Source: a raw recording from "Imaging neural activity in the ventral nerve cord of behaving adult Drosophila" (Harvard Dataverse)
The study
The authors open the dorsal thorax of adult flies and use two-photon imaging to record nerve cord neurons and neck-connective axons during spontaneous behaviour.

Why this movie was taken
It is one of many trials collected to learn when Moonwalker Ascending Neurons (MANs), which project from nerve cord to brain, are active. The line labels a dorsal and a ventral pair. A tethered female stands on a ball. Left: x-z cross-section of the neck connective; GCaMP6s (cyan, calcium), tdTomato (red, activity-independent), both together white. Spots are not individually identified; the fly's left/right is unrecorded. 0.104 µm/px horizontally; vertical is depth, scale unknown. Each frame averages 2 scans, smoothed, without added motion correction; shared shifts or changes suggest tissue motion. Right: infrared side view, one snapshot per frame, so steps and walking direction are unresolved; yellow tint marks movement; black means no video (starts at 0.8 s). 300 frames, 0.821 s apart, 0-245.4 s. Air puffs: 41.2, 43.0, 82.4, 84.0, 86.2, 90.1, 104.6, 106.0, 120.6, 126.7, 128.1, 130.1, 159.8, 172.9, 174.4, 176.2, 180.1, 192.8, 202.0, 206.5, 210.5, 214.0, 217.1, 220.0, 223.8, 228.6 s.

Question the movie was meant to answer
Does calcium in these axons change relative to tdTomato, in which spots, and how does any change relate to movement or puffs?

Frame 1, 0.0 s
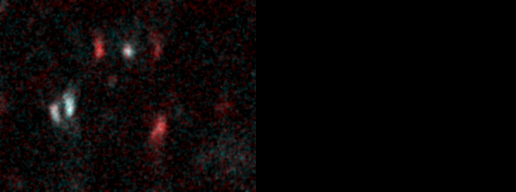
The fly's neck connective carries axons between nerve cord and brain, and this optical cross-section cuts across the ones labelled by the MAN line, so each spot is probably one axon or a small bundle. MANs ascend, so they can tell the brain what the nerve cord's motor circuits are doing. In earlier work the MAN appeared to inhibit forward walking and facilitate backward walking (PMC7047666). When spikes open voltage-gated calcium channels, calcium enters the axon and GCaMP6s brightens over fractions of a second, then fades over a second or more. tdTomato in the same axons ignores calcium and reveals tissue movement. The trial asks whether self-generated movement or air puffs recruit these axons, and which ones.

At this moment the axons differ in their balance of signals. A lateral profile and the middle one of a shallower row of three carry substantial GCaMP6s, while that row's flanking profiles and a deeper one on the other side are dominated by tdTomato. The lateral profile is split into two matching halves, probably one axon that moved between the two averaged scans. Its GCaMP6s could mean higher resting calcium or a fading response, but unequal reporter expression explains it equally well, so one frame cannot show activity. No puff has come, and behaviour is not yet on video, so this is only a provisional baseline.

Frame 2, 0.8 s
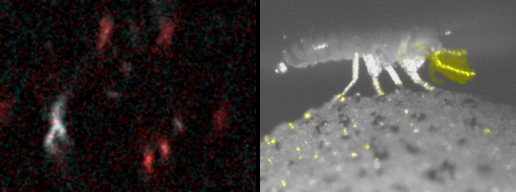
Something inside the fly is distorting the neck connective, and this interval gives no secure sign of MAN firing. The shallow tdTomato-rich axons move shallower while the lateral axon and the deep axon shift deeper, so the tissue stretches or moves partway through a scan rather than translating as a block. The lateral axon becomes a crossed, elongated figure with both reporters still strong. The shallow row's middle axon nearly disappears in GCaMP6s and tdTomato together, which points to it leaving its former place in the section, not to falling calcium. The deep axon appears as two spots with the same reporter balance, probably one axon caught in two positions by the averaged scans.

The first video image shows the fly standing with several legs on a nearly still ball and movement concentrated in front of the head, probably a foreleg. No puff has come, so this movement is spontaneous. A waving foreleg seems a small load for so large a shift, so neck muscles, gut or circulating haemolymph may be pulling the tissue instead; nothing here tells them apart.

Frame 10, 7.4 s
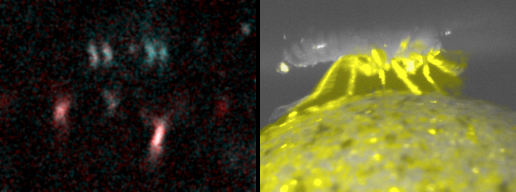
Calcium rises together in the two shallow flanking axons as the fly goes from waving its forelegs to using most of its legs. Through 4.9 s these axons remain dominated by tdTomato while the fly stands. Legs and ball are already moving at 5.7 s, with both axons still low; by 6.6 s GCaMP6s has gained in both, and by 7.4 s its share has grown about fourfold in one and sixfold in the other. The rise therefore starts within about a second of movement onset. Tissue motion alone should not reverse the reporter balance. Their symmetry suggests a bilateral pair receiving shared motor-related input. The deep axon also gains GCaMP6s at 7.4 s, a smaller response just beginning. No puff has come, so recruitment is spontaneous; walking direction is unresolved.

The lateral axon instead loses GCaMP6s relative to tdTomato steadily between 0.8 and 4.1 s, consistent with calcium decaying after activity before or near the start. Each flanking axon appears as a pair of matching spots at 7.4 s, probably one axon caught twice by the averaged scans.

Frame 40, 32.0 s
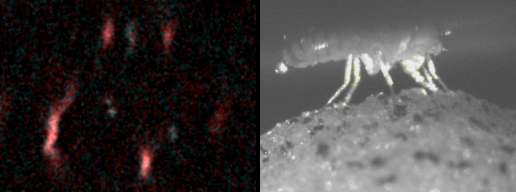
The shallow flanking axons respond briefly near the start of vigorous leg movement rather than throughout it. Their calcium peaks at about 7.4–9 s and by 11.5–12.3 s both are again dominated by tdTomato, then stay so while legs and ball keep moving strongly until 27.9 s. A loss this quick fits GCaMP6s decaying after a short burst of spikes, so these axons probably signal a transition, a particular movement or an early effort; their shared input cannot simply track ongoing leg movement.

The deep axon starts with them but lasts longer. The rise begun at 7.4 s brings its GCaMP6s close to tdTomato by about 10 s and holds it there, with equality at 15.6–17.2 s, before it wanes to tdTomato dominance by 23.8 s. Its input is therefore sustained where the flanking input is brief. The lateral axon regains a modest share during the walk and is highest just as the fly stops, at 28.7–29.5 s, then declines. Its bending and doubling are tissue motion.

By 32.0 s the fly stands still and the main axons are at low calcium, a more useful baseline than the first frame. The middle shallow axon is visible again, supporting displacement rather than silencing. No puff has yet come.

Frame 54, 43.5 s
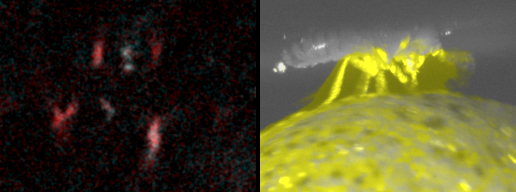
The fly answers the first puffs with movement, but the shallow flanking axons do not answer with calcium. It stands almost still through 40.2 s. Around the 41.2 s puff the legs change stance and the ball turns, and the fly is nearly still again at 41.9 s; at 43.5 s, half a second after the second puff, vigorous leg movement and strong ball motion are under way. Both flanking axons stay dominated by tdTomato throughout, so neither puffs nor leg movement seems sufficient to recruit them, although a rise just beginning at 43.5 s could be missed.

The deep axon gains GCaMP6s modestly at 38.6–39.4 s, before any puff and without obvious leg movement, then keeps a moderate share at 41.9 and 43.5 s. That probably reflects a small calcium rise from another input, with no clear added puff response yet. The lateral axon shows no calcium rise.

The lateral and deep axons sink and return in a repeating cycle, deepest at 32.0 and again at 39.4 s, while the legs stand still. An internal source such as gut, circulation or neck muscle therefore probably moves the connective. A cycle faster than the imaging rate could look this slow.

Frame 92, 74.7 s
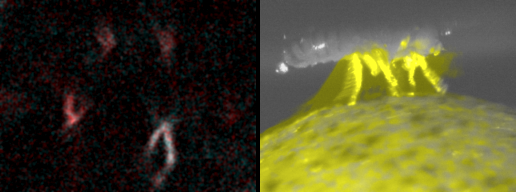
The deep axon rises twice while its neighbours stay quiet, first sharply after the puffs and then for much longer. By 44.3 s, a little over a second after the 43.0 s puff and as vigorous walking begins, its GCaMP6s has doubled its share; it exceeds tdTomato at 45.1 s and falls back to tdTomato dominance by 49 s. Puff, walking onset or both could have driven this first burst.

A slower rise follows from about 54 s. The reporters are equal by 61.6 s, GCaMP6s leads most strongly at 66.5–68.1 s, dips by about 71 s and is near balance again at 74.7 s. The lateral and shallow flanking axons move and deform too yet remain tdTomato-rich, so shared motion does not explain either reversal.

GCaMP6s decays within seconds, so the long elevation suggests repeated firing rather than one burst. It begins more than ten seconds after the last puff, making a direct puff response unlikely. The legs and ball move without pause throughout, including during the low spell at 48–54 s, so movement alone is not sufficient; a particular action, effort or posture may drive it. Middle profiles come and go in both reporters, consistent with displacement.

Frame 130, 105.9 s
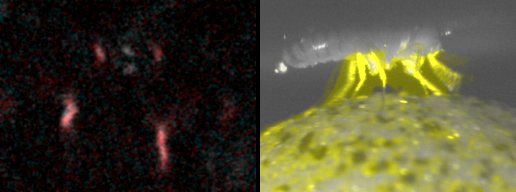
All four main axons are active together by 95 s, but they do not start together. The lateral axon first rises alone, nearing balance at 88.6–89.5 s while the fly stands still and the other axons are low, then fades. As leg movement resumes after a lull at 91.9 s, the shallow flanking pair gains GCaMP6s from 92.7 s and dominates at 94.4–95.2 s, with the deep axon rising alongside. The lateral axon follows, reaching balance only at 96.0 s as the pair is already decaying. The staggered order suggests related but distinct motor inputs, and the pair's symmetry suggests a bilateral signal. The tissue is displaced, but a similar displacement at 79.6 s leaves the flanking pair tdTomato-rich, so motion does not explain their reversal.

Movement at 79.6, 90.3 and 105.9 s lacks the flanking response, again suggesting a particular action or effort. The rise appears about 2.6 s after the 90.1 s puff, so a puff-triggered action remains possible. Yet the puffs at 82.4, 84.0 and 86.2 s come with bouts of movement and leave the flanking pair low.

By 100.9 s the fly is still and the flanking pair has mostly decayed. The deep axon stays close to balance until then and falls to tdTomato dominance by 103.4 s, still without movement.

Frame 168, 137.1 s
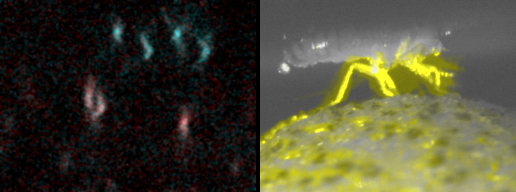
The flanking pair and the lateral axon are recruited in sequence, not as one fixed signal. At 110.0–110.8 s, as leg and ball movement builds, both flanking axons become GCaMP6s-dominated while the lateral axon stays tdTomato-rich and the deep axon changes little. The pair then fades as the lateral axon climbs, reaching balance at 112.4 s while the fly still walks and peaking at 114.1 s just after it stops. At 116.5 s the fly stands nearly still with the pair low and the lateral axon still strongly GCaMP6s-dominated; it declines slowly and reaches baseline only by about 128 s. Its calcium may have been loaded around the end of walking, so ongoing leg movement is not required.

The order then reverses. The lateral axon nears balance from 133.0 s, about three seconds before the flanking pair rises at 136.2–137.1 s during leg movement. The pair's four spots at 137.1 s are probably two axons each caught twice, since both are doubled with the same offset.

The two flanking rises start about 4 and 6 s after the last puffs, while frames within about 3 s of each puff show them low despite leg movement, again favouring a particular motor event. The symmetric flanking axons could be the dorsal MANs, and the independent lateral and deep axons the ventral ones.

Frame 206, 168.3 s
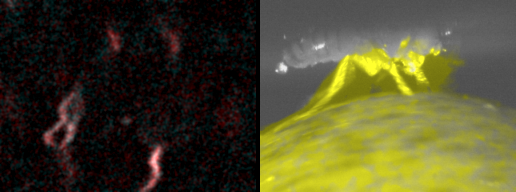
The flanking pair fires in two successive bouts, and the deep axon takes over as the fly halts. The pair's calcium falls between 137.9 and 140.3 s, while the forelegs wave off the ball. It climbs again at 141.2 s as the fly draws its legs tightly under the body on a nearly still ball. Both axons are strongest at 142.0–144.4 s, through the burst of vigorous leg and ball movement that follows, and the lateral axon sits near balance.

The deep axon stays tdTomato-rich until 143.6 s, gains as movement slackens at 145.3 s and is GCaMP6s-dominated at 146.1–146.9 s, when the fly has just stopped. It holds for about four seconds in the standing fly while the lateral axon is low and the flanking pair decays to balance by 147.7 s, so the two deeper axons must receive partly separate inputs.

The last puff was 11 s before the second bout, making a fixed-delay puff response unlikely. Strong ball rotation at 152.7, 163.3 and 168.3 s, the later two after the 159.8 s puff, leaves the flanking pair low and the deeper axons at most partly raised, despite heavy deformation. Fast walking alone therefore seems insufficient. In other flies MAN activity was most prominent during pushing on the ball and backward walking, and weaker during forward walking (PMC10076225), which would fit so selective a response; direction is unresolved here.

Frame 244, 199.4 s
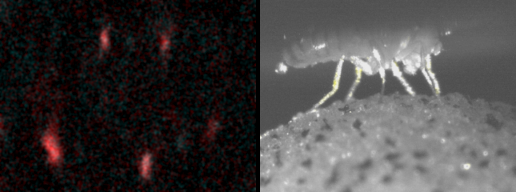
The deep axon has its largest calcium rise so far, together with a strong but shorter flanking burst and nothing visible in the lateral axon. A smaller deep rise comes first: GCaMP6s gains from about 169 s and reaches balance at 171.5–172.3 s as a long walk ends, before the 172.9 s puff, then fades by 176.5 s despite three puffs. At 178.9 s the fly stands and all four main axons are tdTomato-rich.

At 183.8 s, during vigorous leg and ball movement, GCaMP6s overwhelms tdTomato in the deep axon and begins to gain in both flanking axons. Each doubled flanking axon has a GCaMP6s-rich and a tdTomato-rich side, perhaps because calcium changed between the two averaged scans. The pair is GCaMP6s-dominated at 184.7–186.3 s, as strongly as around 95 and 110 s.

By 188.8 s the fly is almost still and the flanking pair is nearer tdTomato, yet GCaMP6s still leads in the deep axon, falling below tdTomato by 190.4 s. Firing may have outlasted the flanking burst, or a very large calcium load cleared slowly.

The joint rise is seen 3.7 s after the 180.1 s puff, so a puff-triggered action remains possible. However, the 192.8 s puff starts vigorous movement with no comparable response in any main axon, so neither puff nor movement seems sufficient; all are low by 199.4 s.

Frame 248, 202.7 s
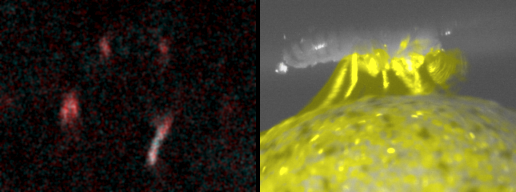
The deep axon probably begins a modest calcium rise as the fly bursts into movement around the 202.0 s puff. It stays tdTomato-rich through 201.9 s, when the legs and ball are already moving strongly; by 202.7 s GCaMP6s matches or exceeds tdTomato along its deeper part but not its shallower end. Calcium may have risen between the two averaged scans while the axon moved. Depth alone is a weaker explanation, since the axon lay as deep at 199.4 s and was still tdTomato-rich, but one frame leaves this provisional.

The fly was motionless until the frame spanning the puff, as before most earlier puffs given while it stood, so the puff probably triggered this movement. The deep axon's input could still be sensory, motor or both. The flanking and lateral axons remain low in calcium despite vigorous leg movement, again showing separate recruitment.

The connective had already deformed at 199.4–201.1 s, while the legs stood still. This is one more turn of the sinking and returning cycle that has recurred every 5–9 s in standing and walking alike, so it more likely comes from gut, circulation or another internal rhythm than from preparation for movement. It raises calcium in no main axon.

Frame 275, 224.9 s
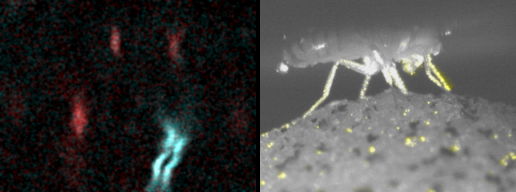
The deep axon has three calcium rises here while the lateral and flanking axons stay tdTomato-rich, so its input is strikingly selective. After 202.7 s its reporters hover below balance until 206.0 s; then GCaMP6s far outweighs tdTomato at 206.8–208.5 s, during strong leg and ball movement, and wanes to balance by about 211 s. A second, shorter rise appears at 215.0 s, just before the fly pauses, and has gone by 216.7–217.5 s.

The third starts gradually. GCaMP6s reaches balance by 222.4 s, before the 223.8 s puff, and then doubles between 224.1 and 224.9 s as the fly comes to rest. The two matching strands at 224.9 s are probably one axon caught twice.

Each sharp increase lies close to a puff (206.5, 214.0 and 223.8 s), so a contribution from puffs is possible. Yet the puffs at 210.5 and 217.1 s come with falling calcium, so puffs do not simply drive firing, nor does vigorous movement sustain it. This axon was also high as the fly halted at 146.1, 171.5 and 188.8 s, so stopping, bracing or a posture change could instead drive it; these frames cannot separate the causes.

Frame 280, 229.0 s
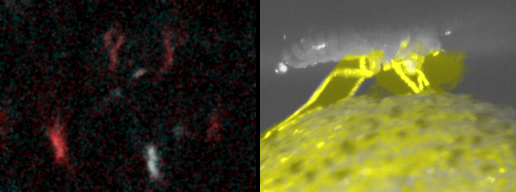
The deep axon's large calcium rise subsides with no visible response in its neighbours. GCaMP6s still far outweighs tdTomato through 227.3 s while the fly stands almost motionless, so high calcium in this axon does not need concurrent stepping. tdTomato's share has grown by 228.2 s, and by 229.0 s the reporters are near balance, consistent with firing having slowed or stopped and calcium being cleared. Its two strands merge at 225.7 s, supporting one axon caught twice; at 228.2 s the lateral axon doubles too, again pointing to tissue motion.

The fly is motionless through 227.3 s and its legs begin to move in the frame that spans the 228.6 s puff, as with earlier puffs given while it stood, so the puff probably started this bout. By 229.0 s the legs and ball move vigorously, yet the lateral and flanking axons stay tdTomato-rich. Movement onset alone therefore does not immediately recruit them; it is too soon to judge a later response to the puff. Middle profiles enter the section at 227.3 s in both reporters while the legs are still. That fits the connective's recurring internal displacement, not a sign of coming movement.

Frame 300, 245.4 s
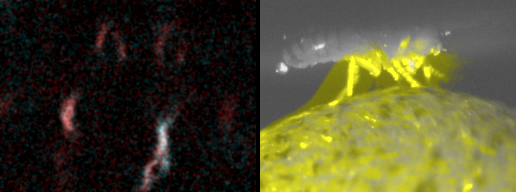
The deep and lateral axons rise at staggered moments while the flanking pair stays quiet throughout continuous walking. The deep axon's earlier rise falls below balance by 231.4 s, and it recovers briefly to GCaMP6s dominance at 233.1 s. The lateral axon gains from about 232 s, reaches balance only at 238.0 s, and wanes gradually to its earlier low share by 245.4 s. At 237.2–238.0 s the deep axon is leaning towards tdTomato while the lateral one climbs, opposite changes that argue against a shared motion effect. About a second later the deep axon is GCaMP6s-dominated, at 238.8–239.6 s; it is tdTomato-rich at 242.9 s, consistent with a brief burst rather than its earlier sustained rises.

At 245.4 s the deep axon's shallower stretch is GCaMP6s-rich and its deeper end is not, the reverse of 202.7 s, so depth alone does not set its ratio; a new rise has probably begun.

The rises peak about 4.5–11 s after the last puff and the final one comes 17 s after it, so a direct response is unlikely. Movement persists without pause, so across the trial these axons probably report particular actions, efforts or postures, through partly separate inputs.

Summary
Axons in the fly's neck connective carry signals between nerve cord and brain. When labelled axons fire, calcium entry raises GCaMP6s against calcium-insensitive tdTomato. Four main axons, two shallow flanking, one lateral and one deep, all showed low-calcium baselines, as in the standing fly at 32.0 s.

The flanking pair rose together in six bursts of several seconds, around 6.6–10, 93–97, 110–113, 136–140, 141–147 (the strongest) and 184–187 s, suggesting shared input. The lateral axon rose at 88.6, 96–100, 112–122, 133–145 and 238 s, twice following a flanking burst by one to four seconds. The deep axon was recruited most often, including around 8–18, 44–46, 55–79, 93–101, 146–150, 171–173, 184–189, 207–211, 215, 222–229, 233 and 239 s. Throughout, the connective sank and returned every 5–9 s, standing or walking, and deformed further, doubling axons and moving others through the section. These axons probably tell the brain about particular actions, efforts or postures.

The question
Partly. GCaMP6s clearly changes relative to tdTomato in all four main axons: compare the flanking pair at 32.0 and 142.8 s, the lateral axon at 110.8 and 114.1 s, and the deep axon at 178.9 and 183.8 s. Neighbours keeping their ratio under the same motion argue against artefact.

Flanking bursts began during leg movement or posture change, but long strong walks (152.7–155.9, 160–171, 202–215 s) did not recruit the pair. In other flies MANs were most prominently active during pushing and backward walking, and less in forward walking (PMC10076225), which could explain this, though direction is unresolved here. The lateral and deep axons could be high during standing (114–119 s; 146–150, 225–227 s).

Puffs given to the standing fly were usually followed at once by movement, yet averaged over all puffs no axon's ratio rose in the next 2–3 s. Puffs were neither necessary (6.6–7.4 s) nor sufficient, though deep rises near 43.0, 206.5, 214.0 and 223.8 s might include a contribution. Axon identity and sub-second events remain unresolved.

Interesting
1. The flanking axons rise and fall together (correlation of their ratios 0.91), while the deep and lateral axons follow separate courses (−0.11). Another fly of this line shows the same pattern, with a synchronous shallow pair and independent deeper axons. The flanking pair could be the dorsal MANs sharing bilateral input; I am confident of the synchrony, but not the identity. Tracing each axon to its cell body, or imaging dorsal and ventral MANs in separate lines, would test this.

2. The deep axon sometimes rises or stays high as the fly halts (146.1, 171.5, 224.9 s) but not at other halts (29.5, 156.8, 178.1 s). It may report stopping, bracing or a sustained state, or clear a large calcium load slowly. The elevations are secure, the cause is not. Voltage imaging or electrophysiology with high-speed video of legs and abdomen would separate these.

3. The connective moves rhythmically with the same amplitude whether or not the legs move, so the shifts before stepping at 199–201 s and 227.3 s are probably not motor preparation. Because axons also bend and double within a single image, the true rhythm may be faster than it looks. Heartbeat, gut or breathing movements are candidates. I am confident of the rhythm and unsure of its source or true rate. Faster imaging with simultaneous recording of heart and gut could identify it.

